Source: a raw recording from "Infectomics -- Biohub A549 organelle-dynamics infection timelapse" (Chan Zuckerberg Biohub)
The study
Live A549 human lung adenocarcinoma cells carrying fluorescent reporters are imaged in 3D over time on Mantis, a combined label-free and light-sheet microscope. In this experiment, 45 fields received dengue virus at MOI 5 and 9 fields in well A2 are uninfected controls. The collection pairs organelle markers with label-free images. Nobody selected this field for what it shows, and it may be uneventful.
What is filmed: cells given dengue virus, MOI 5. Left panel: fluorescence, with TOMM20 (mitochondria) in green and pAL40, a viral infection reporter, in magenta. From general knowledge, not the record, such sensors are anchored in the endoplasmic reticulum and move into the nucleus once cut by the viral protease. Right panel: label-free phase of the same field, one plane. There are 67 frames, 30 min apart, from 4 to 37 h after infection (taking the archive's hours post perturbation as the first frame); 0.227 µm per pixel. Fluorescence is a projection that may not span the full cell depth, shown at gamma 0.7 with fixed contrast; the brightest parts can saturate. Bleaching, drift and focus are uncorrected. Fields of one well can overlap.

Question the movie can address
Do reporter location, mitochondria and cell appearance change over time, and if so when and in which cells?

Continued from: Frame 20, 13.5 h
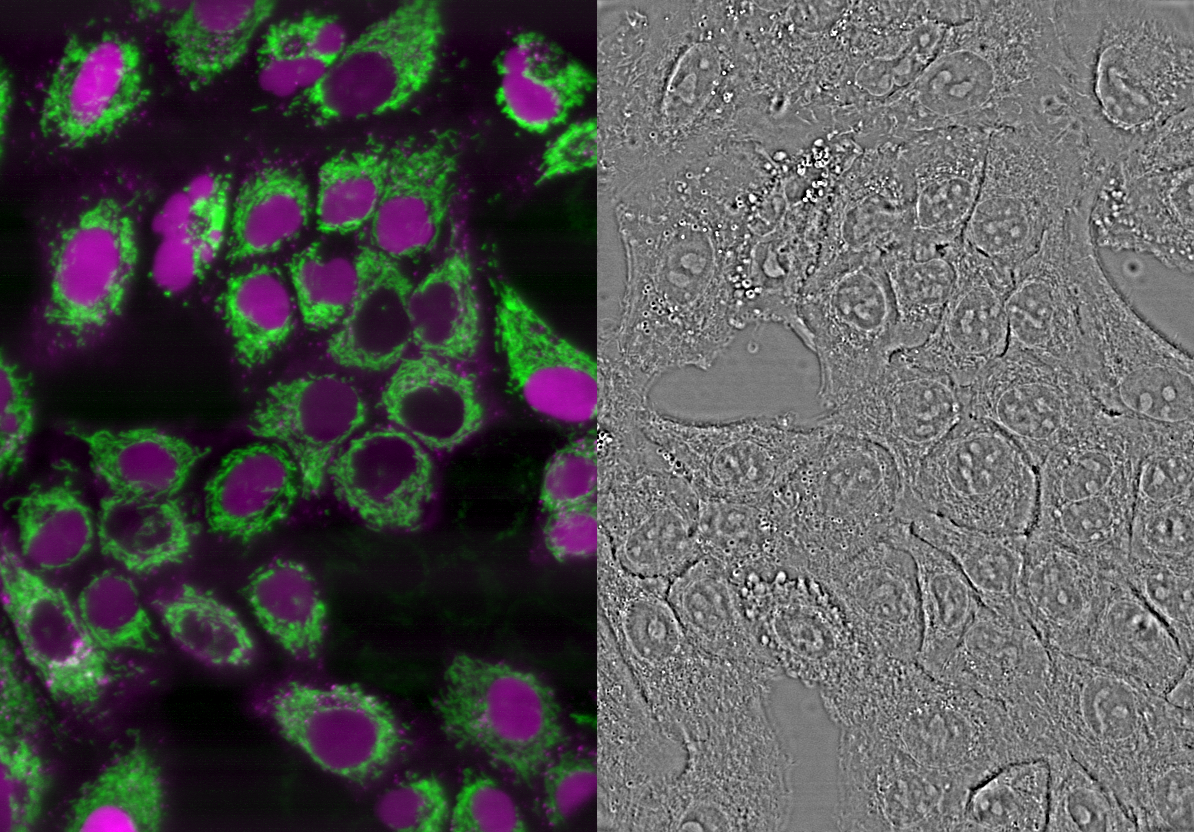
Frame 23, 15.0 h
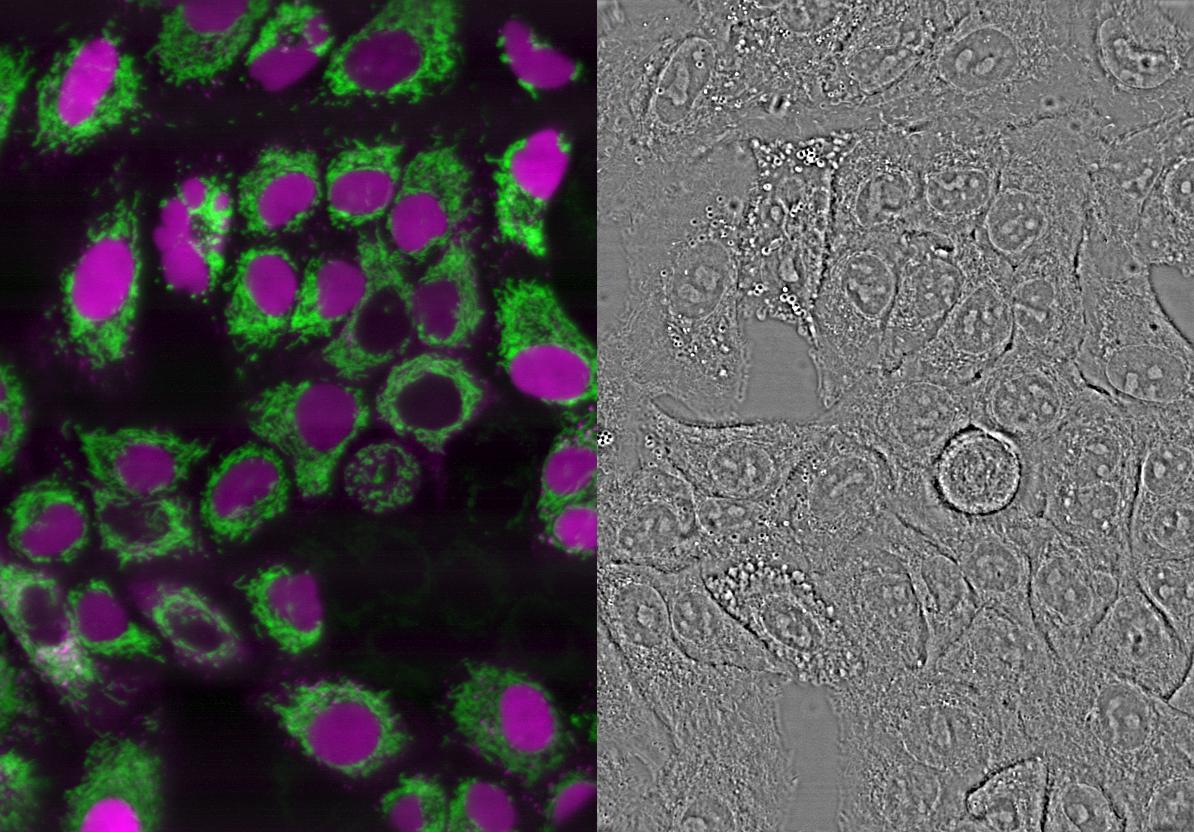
A reporter-dark cell in the central sheet enters mitosis, so cells here still divide at 15 h. Its flat nucleus still has nucleoli at 13.5 h; by 14.5 h the nuclear outline and nucleoli are fading, and by 15.0 h it is a compact sphere with short, scattered mitochondria. That order fits nuclear breakdown and Drp1-driven fission, not viral damage. Its dark neighbour stays spread with threaded mitochondria.

Nuclear reporter rises modestly in several flat cells, including the central neighbour beside the mitotic cell, while adjacent nuclei remain nearly empty. This keeps cleavage after asynchronous infection plausible, and the brightening cells still have mitochondrial threads.

Part of the cell-free gap closes as neighbouring cytoplasm spreads into it, beginning with a ruffled edge at 14.0 h. The vesicle-filled cell narrows, its reporter-positive lobes persisting. The upper-right cell with the indented nucleus retains only sparse, patchy TOMM20 signal, perhaps from mitochondrial redistribution or depth. The vesiculated lower-left cell remains unrounded, still favouring stress over mitosis.

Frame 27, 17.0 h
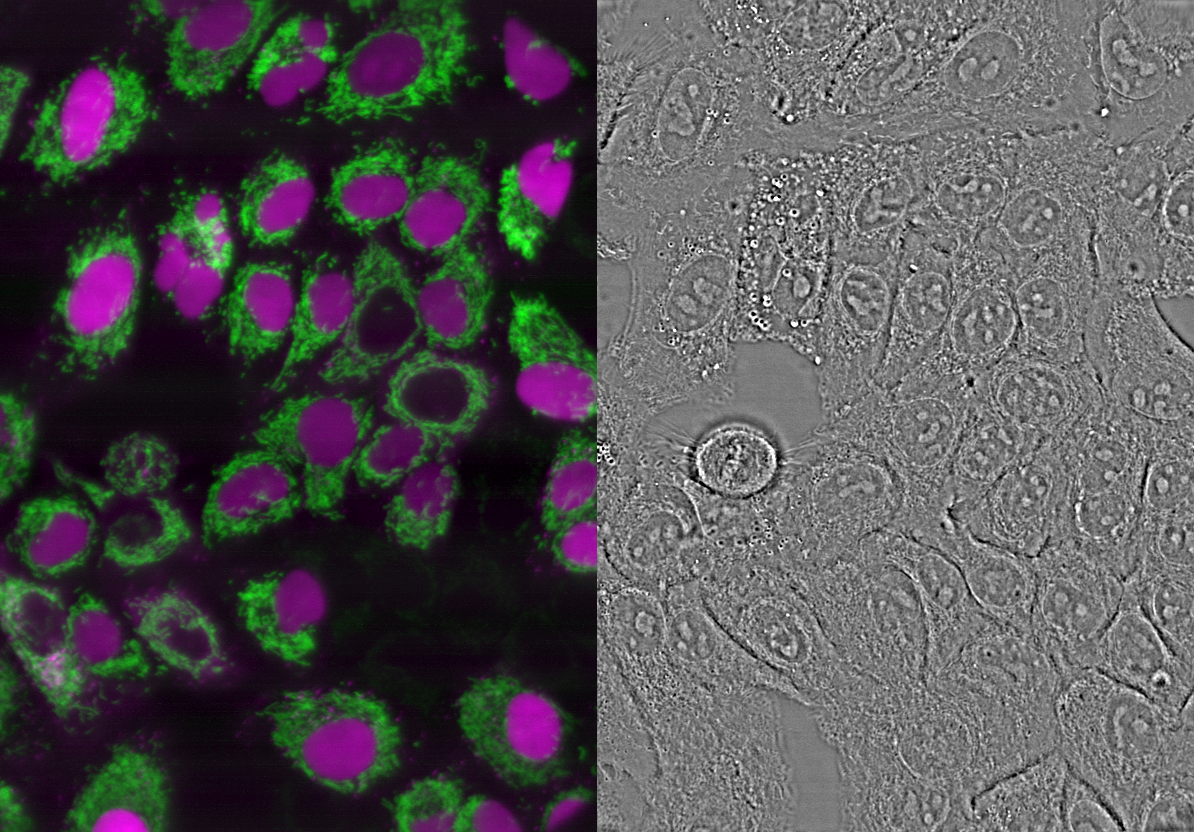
A reporter-dark mother has produced daughters that gain nuclear reporter, probably because viral protease has become active in this lineage. The mitotic cell has divided by 15.5 h, and its daughters are flat by 16.0 h. Their mother's nucleus was nearly dark; theirs already carry slightly more reporter at 16.0 h and about double the mother's level by 17.0 h, while two undivided dark neighbours stay dark. Uncleaved sensor could in principle be trapped on chromatin as nuclear envelopes reform. However, two uninfected cells followed through mitosis in this experiment kept sensor out of their daughters' nuclei for hours. A gradual rise also fits continuing cleavage better than one-off trapping.

A reporter-positive cell below the gap, spread at 16.5 h, is a sphere on retraction fibres by 17.0 h. Its nuclear reporter has dispersed and its mitochondria are short and scattered, so nuclear reporter does not prevent mitotic entry.

The vesiculated lower-left cell loses its marginal blebs from 16.5 h and respreads, still reporter-dark, so its stress was reversible. The other vesicle-filled cell keeps its reporter-positive lobes; most other cells retain threaded mitochondria.

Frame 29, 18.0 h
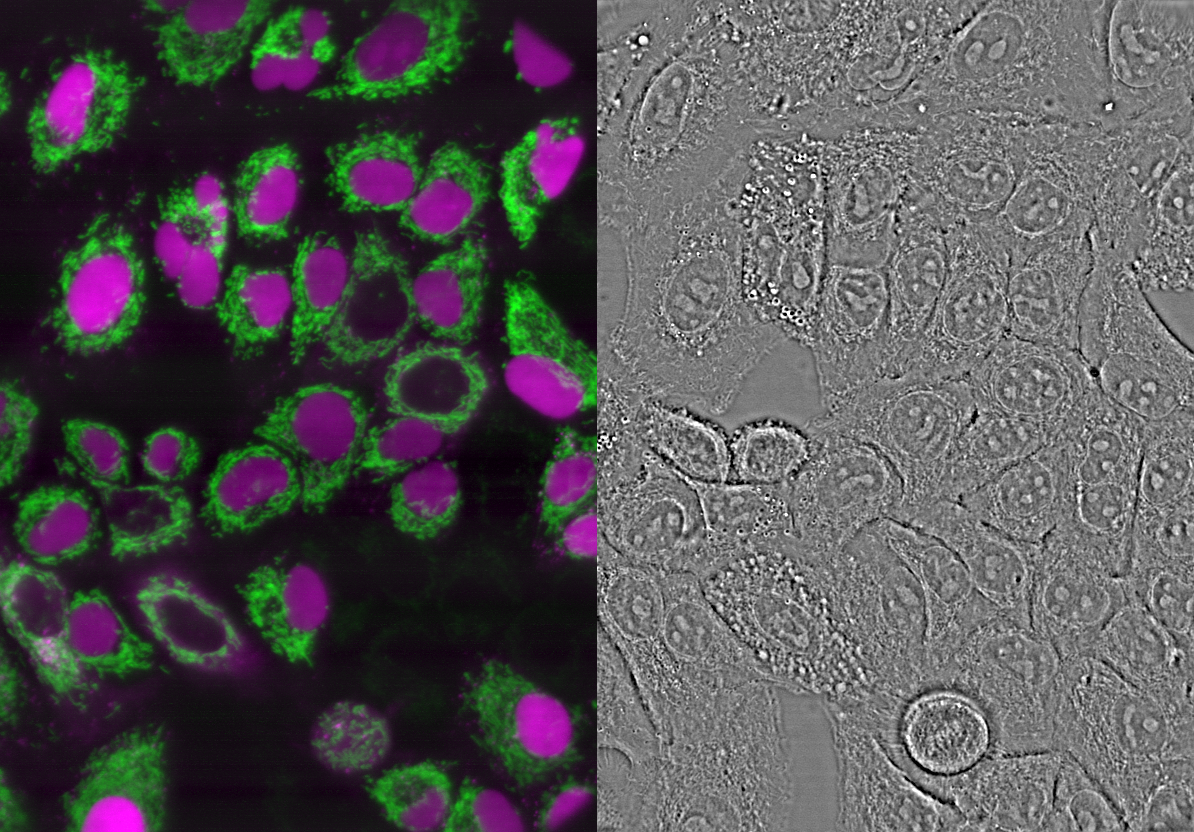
Mitosis empties and refills the nuclear reporter, showing how mobile it is. The rounded cell below the gap is two daughters by 17.5 h, with dim nuclei and short mitochondria. By 18.0 h, as they begin to flatten, reporter fills both nuclei again and mitochondria gather around them. Their mother was already positive, so re-import of existing, probably soluble reporter through newly formed envelopes explains this without new cleavage.

The strongly positive lower-centre cell is still spread at 17.5 h but a sphere at 18.0 h, its reporter dispersed among scattered mitochondria. This second example reinforces that a reporter-filled nucleus does not prevent mitotic entry.

The two central dark nuclei remain dark, so reporter entry is still not universal. A lower-left dark cell abruptly develops vesicles or blebs at 18.0 h while staying elongated and nuclear-reporter negative. It is probably the cell that recovered earlier, which would make its stress recurrent rather than resolved; infection as the cause remains unproven.

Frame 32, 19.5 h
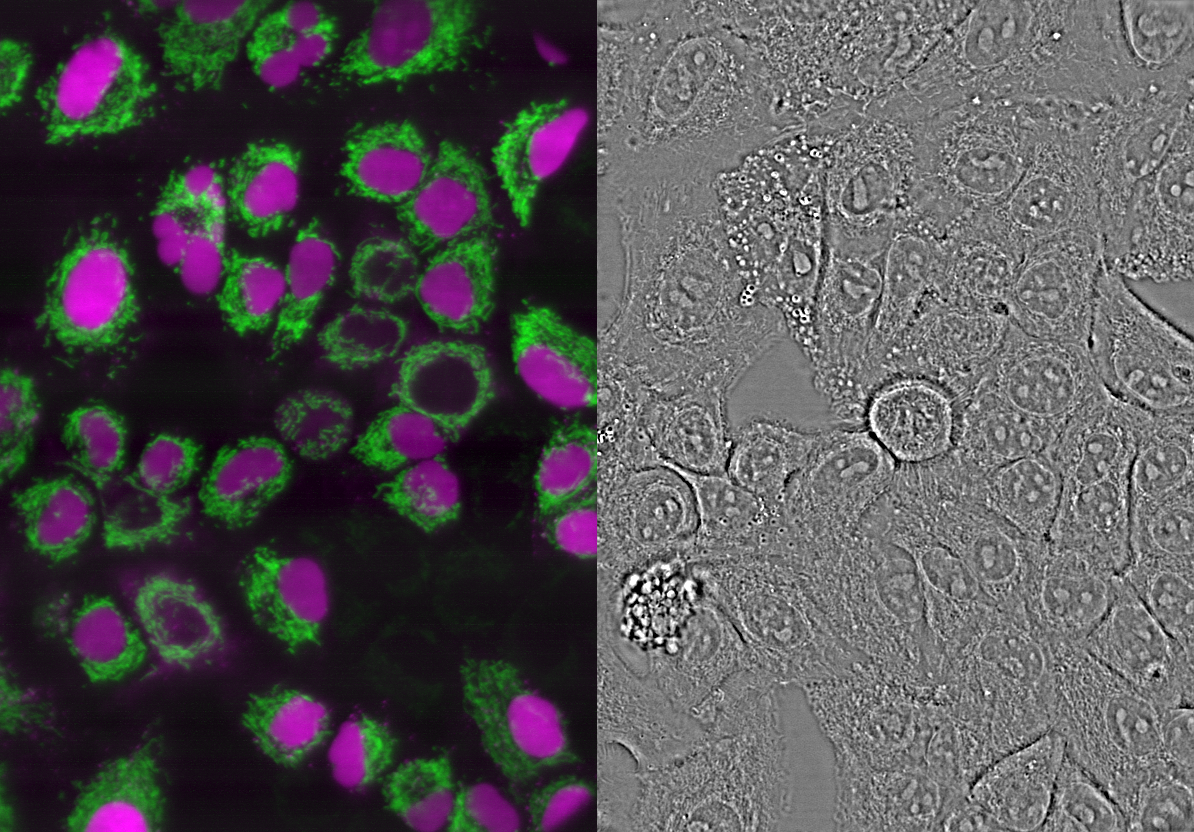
A reporter-dark cell beside the lower-left sheet dies, the first clear death here. It is spread at 18.5 h with its reporter mainly in a perinuclear patch, collapses by 19.0 h into a blebbed, highly refractile body with clumped mitochondria, and has lost most TOMM20 signal by 19.5 h. This suggests apoptosis, though late membrane rupture or lifting out of the imaged depth could explain the fading. Death came without strong nuclear reporter, so infection as its cause is unproven. The neighbouring vesiculated cell loses its blebs by 19.5 h, so its stress is again reversible.

Division continues. The lower-centre sphere yields daughters with reporter-filled nuclei by 18.5 h. One central dark cell rounds at 18.5 h, divides by 19.0 h and respreads by 19.5 h; its daughters remain nearly dark, so mitosis alone has not promptly loaded these nuclei, although earlier dark-born daughters filled later. A spread reporter-positive central cell rounds at 19.5 h, its nuclear reporter dispersing.

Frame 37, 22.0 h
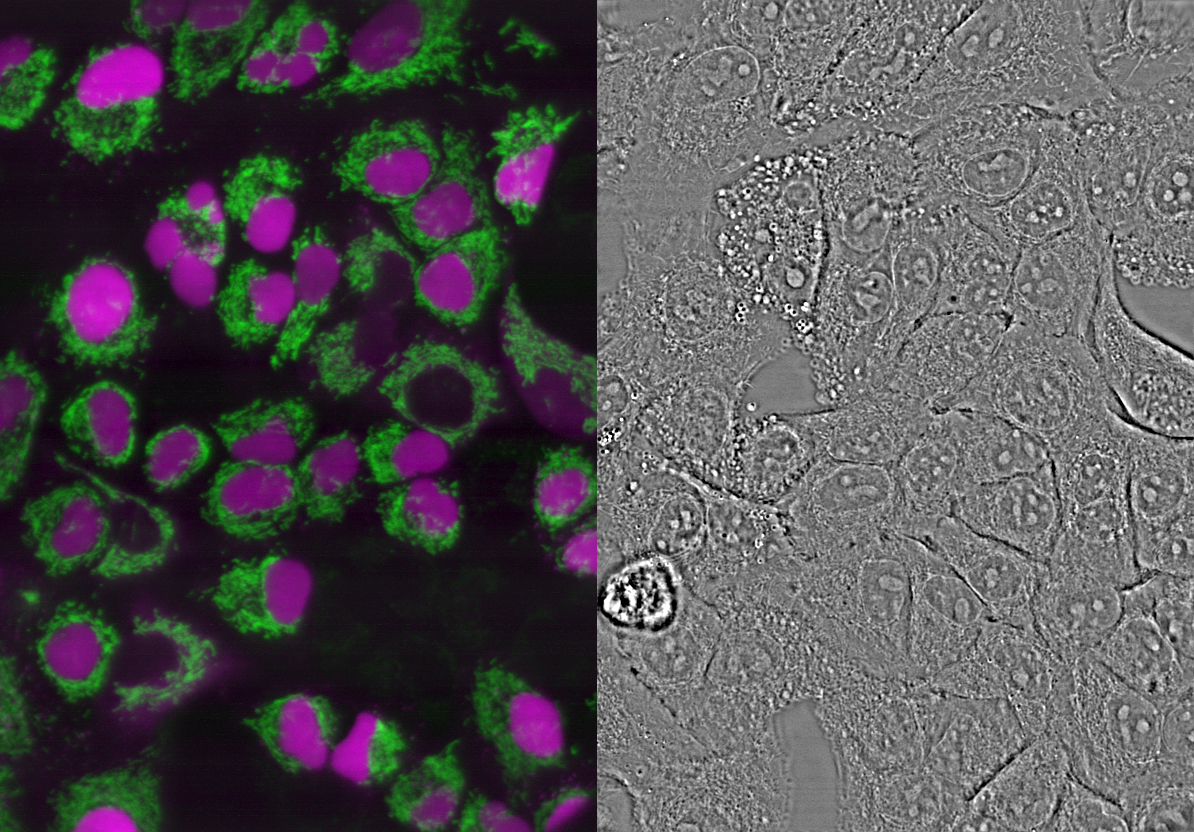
Cell division again refills nuclei that were already reporter-positive, while dark-born nuclei stay faint, so mitosis alone does not determine nuclear loading. The central rounded cell is two small, positive daughters by 20.0 h; they flatten by 20.5 h and their mitochondria spread around the nuclei, fitting re-import of existing soluble reporter. The dark-born central daughters remain faint about three hours after division, even though their mitochondria move aside and expose the nuclei from 21.0 h. Their undivided dark neighbour also stays dark. The difference fits cells lacking protease activity, but low reporter expression could explain it too.

The right-edge positive cell abruptly loses its sharp nuclear signal at 22.0 h, as reporter spreads through a thick-edged cell. Nuclear envelope breakdown is likely; rounding would confirm it.

The dead cell condenses into a refractile sphere by 21.0 h. Vesicles or small blebs appear at 22.0 h around a different dark cell just above, beside a positive one, while the cell that vesiculated earlier stays smooth. Brief stress of this kind is therefore not confined to one cell. Most mitochondria elsewhere stay threaded.

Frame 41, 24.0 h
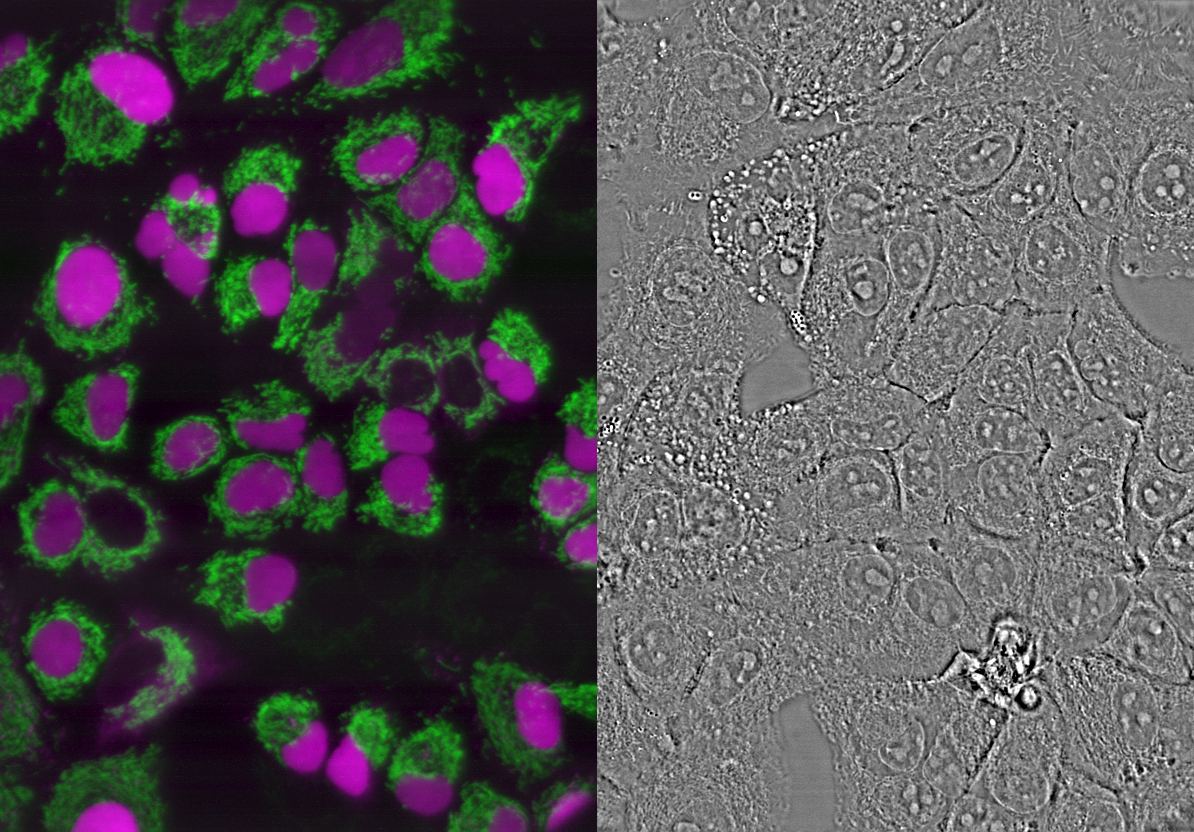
Two neighbouring cells go through mitosis almost together, and their daughters keep opposite reporter states. The right-edge cell, positive before division, rounds by 22.5 h, confirming the suspected envelope breakdown; by 23.0 h its daughters have reporter-filled nuclei. The undivided dark central cell rounds at 22.5 h and divides by 23.0 h, but its daughters still have dark nuclei inside mitochondrial rings at 24.0 h. Re-import of reporter already made soluble, probably by viral cleavage, fits this best; low expression in the dark lineage remains possible.

Several positive cells now bunch their mitochondria against one side of indented nuclei, most clearly the new right-hand daughter and the lower-centre daughters. In Zika-infected cells, actin, tubulin and vimentin gather around the nucleus (PMC10766649), so infection may contribute to crowding here, but respreading after division could too, and some uninfected cells in this experiment also have notched nuclei.

A refractile, blebbing body appears in the barely labelled lower sheet at 23.0 h and collapses into a ragged remnant by 24.0 h, suggesting apoptosis; without label, its infection is unreadable.

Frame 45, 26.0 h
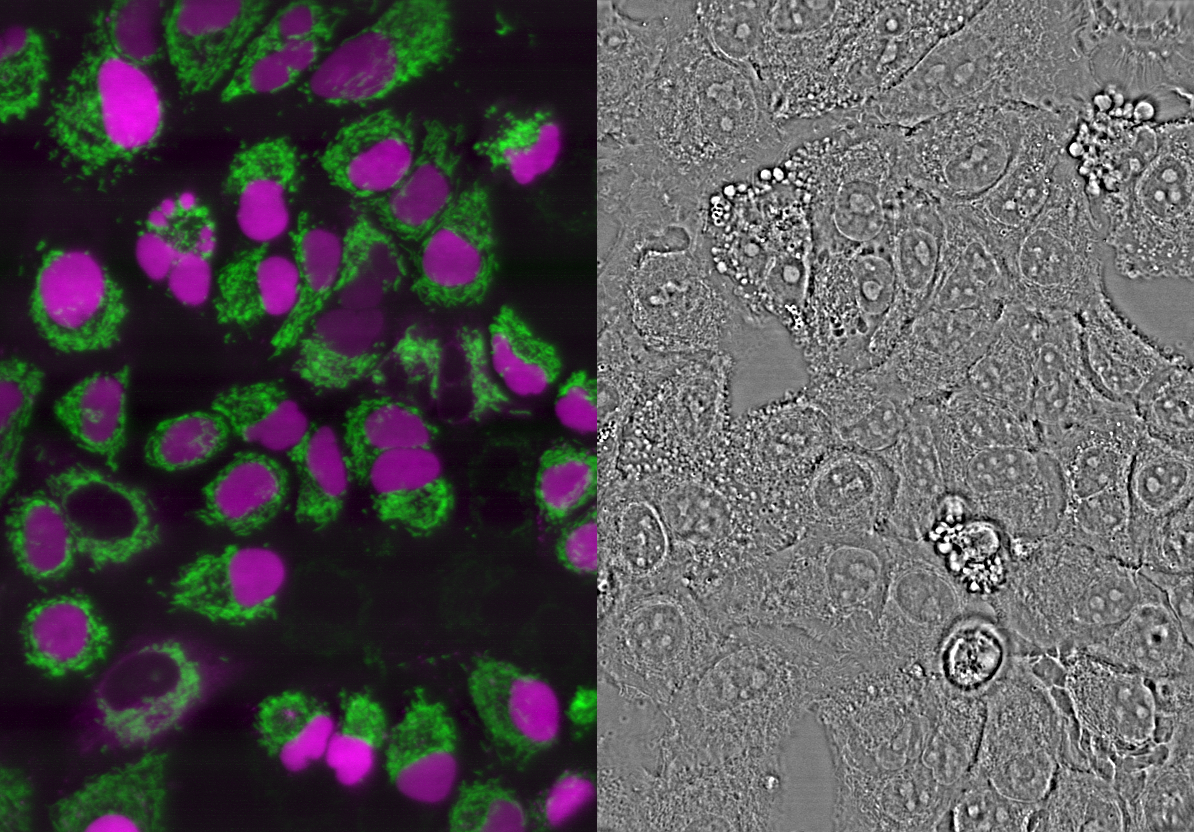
A strongly reporter-positive cell now appears to be dying, the clearest such case so far. The upper-right cell, whose nucleus is still smooth at 25.5 h, contracts by 26.0 h into a cluster of blebs with clumped mitochondria. Its shrunken, irregular nucleus keeps the reporter, whereas mitotic cells here dispersed it, so apoptosis is more likely than division. Virus-induced death is plausible, but a barely labelled neighbour of the lower-sheet corpse also starts blebbing by 25.0 h, and that corpse condenses into a refractile sphere. Death is therefore not confined to cells with visible reporter.

Near the lower left, a cell with obvious cytoplasmic reporter exposes a dark nucleus as its mitochondria rearrange. This cell expresses the reporter yet excludes it, as expected without cleavage. The central daughters born at 23.0 h also stay dark. The dark-born pair from 19.0 h is changing, however: with no new division, their nuclei now hold roughly twice the reporter they had at 19.5 h. Late cleavage, perhaps from a later infection, would explain that.

The vesicle-filled cell's upper reporter lobes divide into smaller bodies around its mitochondria while marginal blebs enlarge; its nucleus is lobed, multiple or fragmenting.

